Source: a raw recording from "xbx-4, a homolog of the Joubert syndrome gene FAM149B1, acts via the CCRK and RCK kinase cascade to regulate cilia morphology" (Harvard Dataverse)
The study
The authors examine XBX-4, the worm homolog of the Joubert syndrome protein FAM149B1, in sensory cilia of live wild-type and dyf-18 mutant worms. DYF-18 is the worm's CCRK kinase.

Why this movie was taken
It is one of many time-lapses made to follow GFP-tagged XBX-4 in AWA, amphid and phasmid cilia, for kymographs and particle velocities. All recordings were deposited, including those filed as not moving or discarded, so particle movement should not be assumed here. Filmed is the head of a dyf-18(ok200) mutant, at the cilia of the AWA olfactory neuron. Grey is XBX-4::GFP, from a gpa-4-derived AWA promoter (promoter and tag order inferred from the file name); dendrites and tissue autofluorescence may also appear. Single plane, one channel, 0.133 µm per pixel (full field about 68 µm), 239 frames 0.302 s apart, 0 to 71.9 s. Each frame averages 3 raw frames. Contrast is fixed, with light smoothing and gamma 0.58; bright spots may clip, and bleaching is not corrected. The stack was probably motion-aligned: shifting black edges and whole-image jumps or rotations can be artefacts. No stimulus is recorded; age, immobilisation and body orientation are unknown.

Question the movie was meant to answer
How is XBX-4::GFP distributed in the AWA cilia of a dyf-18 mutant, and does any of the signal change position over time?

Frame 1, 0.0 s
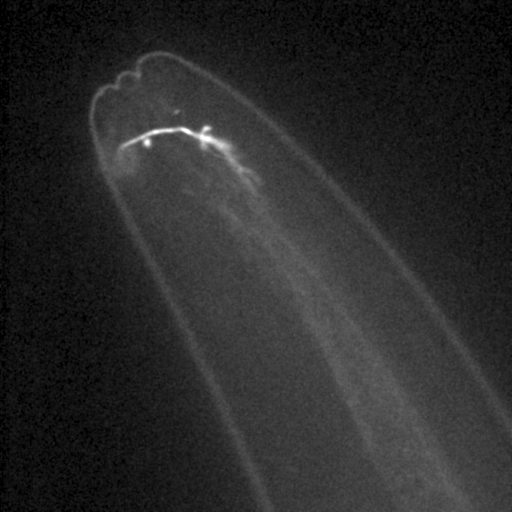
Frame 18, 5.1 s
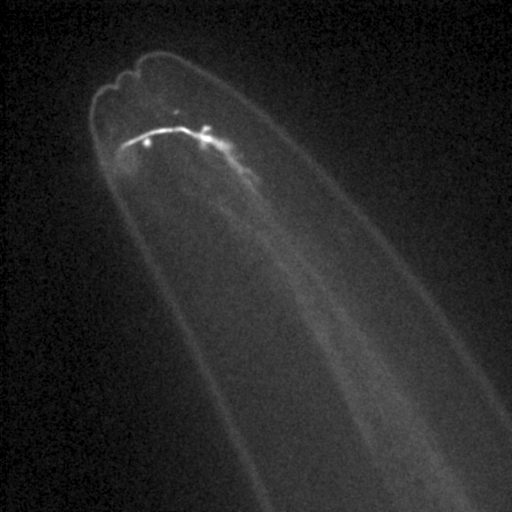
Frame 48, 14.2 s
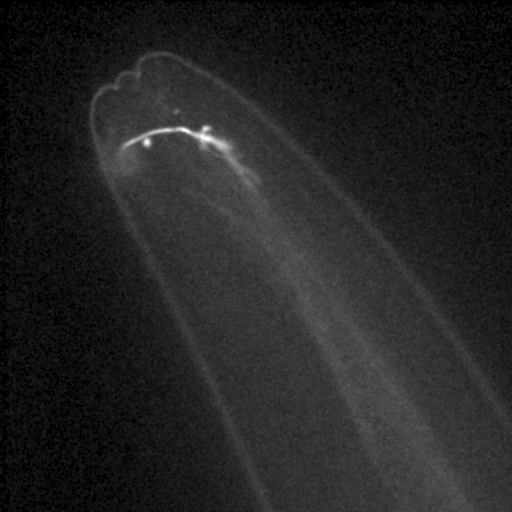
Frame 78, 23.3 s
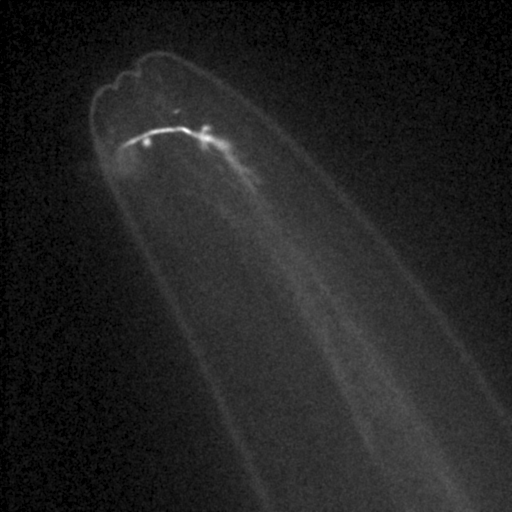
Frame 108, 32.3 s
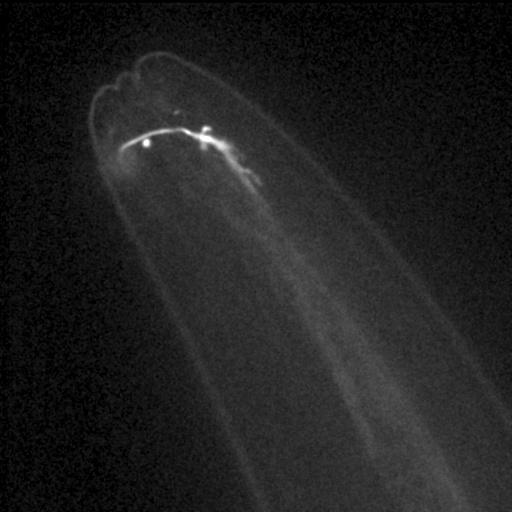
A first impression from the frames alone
XBX-4 travels outward along an AWA cilium that lacks DYF-18. Seen, from the kymograph-based notes: XBX-4::GFP patches move from the knot to the far end throughout the recording at about 0.55 to 0.75 µm/s. The brightest leaves the knot near 48 s and nears the end at about 64 s, and is partly visible by eye. Known: kinesin-2 IFT in worm cilia has similar speeds. Inference: XBX-4 probably rides anterograde IFT, and DYF-18 is not required for that movement. This was worth testing because DYF-18 acts with DYF-5 on IFT motors and cilium shape. No IFT protein is labelled, and there is no matched wild type, so any change in speed or frequency is unknown.

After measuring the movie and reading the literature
Cilium protein XBX-4 travels outward without DYF-18 kinase
In one worm lacking the kinase DYF-18, bright patches of the cilium protein XBX-4 move steadily from the base towards the tip of a smell neuron's cilium at about 0.65 micrometres per second, which is real but is what the recordings were made to measure.

In this dyf-18 worm the AWA ending is a smooth process running from a bright knot of stubs towards the nose. A kymograph shows XBX-4::GFP patches leaving the knot and travelling to the far end for the whole recording, while nothing travels in the stretch behind the knot. The patches move at 0.6-0.7 µm/s in 4 of 4 blocks, with 6-7 times the power of frame-shuffled data and at most 1.6 times in reverse. The patch named by the first reader leaves near 48 s and nears the end at about 64 s, at 0.65 µm/s.

Tests that could not be run: a kymograph from raw unaligned frames, co-movement with an IFT protein, and loss of a kinesin. Residual alignment error is too small to explain travel over 10 µm, and the neighbouring stretch of the same fibre shows no preferred direction. The movie is a single plane, so there is no stack projection, but a tilted cilium would make true speeds higher. Averaging three raw frames blurs a patch by about 0.2 µm, and patches move about 0.2 µm per frame while roughly 3 µm apart, so neither averaging nor sampling should create the tracks (inference from the measured speed and frequency). Against a perfectly clean result, the time-reversed control gave 0 and 3 tracks beside 5 and 12 real ones, and early and late speeds differ somewhat.

One-way movement is present in 4 of 4 dyf-18 movies, at 0.4, 0.65, 0.7 and 0.6-1.6 µm/s. In the other three the base was inferred from shape, and in 027 one arm could be read as moving inward. Of two wild-type movies one is weakly positive and one negative, so no comparison with wild type is possible.

The simplest explanation is anterograde intraflagellar transport: kinesin-II moves at about 0.5 and OSM-3 at about 1.3 µm/s in worms. The motion is seen; the carrier and the motor are not. That DYF-18 is dispensable holds only if the allele is a true loss of function, and speaks only for the four movies counted.

The finding is not new. The dataset record describes XBX-4::GFP movement in AWA of wild-type and dyf-18 animals, with kymographs and velocities. The paper could not be opened. The nearest paper opened, the review PMC9454703, covers the motors and DYF-18 but not XBX-4.

One lead remains: in movie 014, 1 of 4, XBX-4 speeds up from 0.6 to 1.6 µm/s, which is faster than the OSM-3 value read and has no tested cause.

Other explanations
1) Alignment, drift or focus artefact: about 1%. Adjacent fibre shows no directional signal, neighbouring spot is stable to <0.2 px sd, shuffling removes the signal, time reversal leaves 0 and 3 tracks. The first reader's own test, raw unaligned frames, could not be run.
2) Vesicles or a motor other than kinesin-2: about 9%. Speed and confinement to one side of the knot fit IFT, but nothing in the movie names the motor; 1.6 µm/s in 014 is faster than the OSM-3 value read.
3) Movement in a dendrite or ectopic branch rather than a cilium: about 5%. The inferred dendrite side is static in the main movie, and the inferred dendrite in 014 (0-14 µm, left fibre) is near baseline.
4) DYF-18 changes XBX-4 speed or frequency (compatible with the best explanation): cannot tell. dyf-18 movies range from 0.4 to 1.6 µm/s, and wild type is too weak.

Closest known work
Nearest source, not openable: PMC8692433; per its deposit, the same protein, neuron, mutant and measurement.
Nearest paper opened: PMC9454703 (passages read), review; kinesin-II ~0.5 and OSM-3 ~1.3 µm/s with gradual hand-over; DYF-18 loss lengthens cilia; reference 156 (Burghoorn 2007, title only) reports that dyf-5 loss affects kinesin-2 docking and undocking and lowers speed. Same motors and pathway; no XBX-4.
PMC9391949 (passages read): XBX-4 regulates DYF-18 in several neuron types; dyf-18(ok200) AWA morphology; no XBX-4 movement in the passages read.
PMC11593760 (passages read): IFT measured in the AWA proximal stalk, and periciliary branches; OSM-6, no dyf-18.
PMC13126320 (passages read): xbx-4 behaviour.
PMC10281263 (passages read): interview, citation only.
PMC3555793 (read): DYF-5 relatives; mammalian IFT ~0.4 µm/s.
PMC11217292 (opened, search terms not found).
Left as new after these: nothing in the main finding; possibly the speed differences between dyf-18 cilia.

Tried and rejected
First spectra returned NaN at the speed extremes and were rerun. Some short windows still gave NaN (014 left fibre distal, 006 branch, 059 stalk) and were not used. The 0.3 µm/s 'peak' in wild-type 059 is matched by reverse and zero-speed power (brightness steps), so it is not movement. Early patch counts near the knot are unreliable. In the 071 spike-in test the recovered ratio did not rise with spike strength (0.65, 0.56, 0.53), so the method is not well calibrated there and 071 is only suggestive. Genotype comparison of speeds was dropped. The shuffled directional-ratio test was run only on the main movie and the wild types; 027, 006 and 014 rest on power against shuffled data and on the kymographs. Not run: retrograde spike-in, raw-frame kymograph, blind tracking, two-colour and kinesin tests.

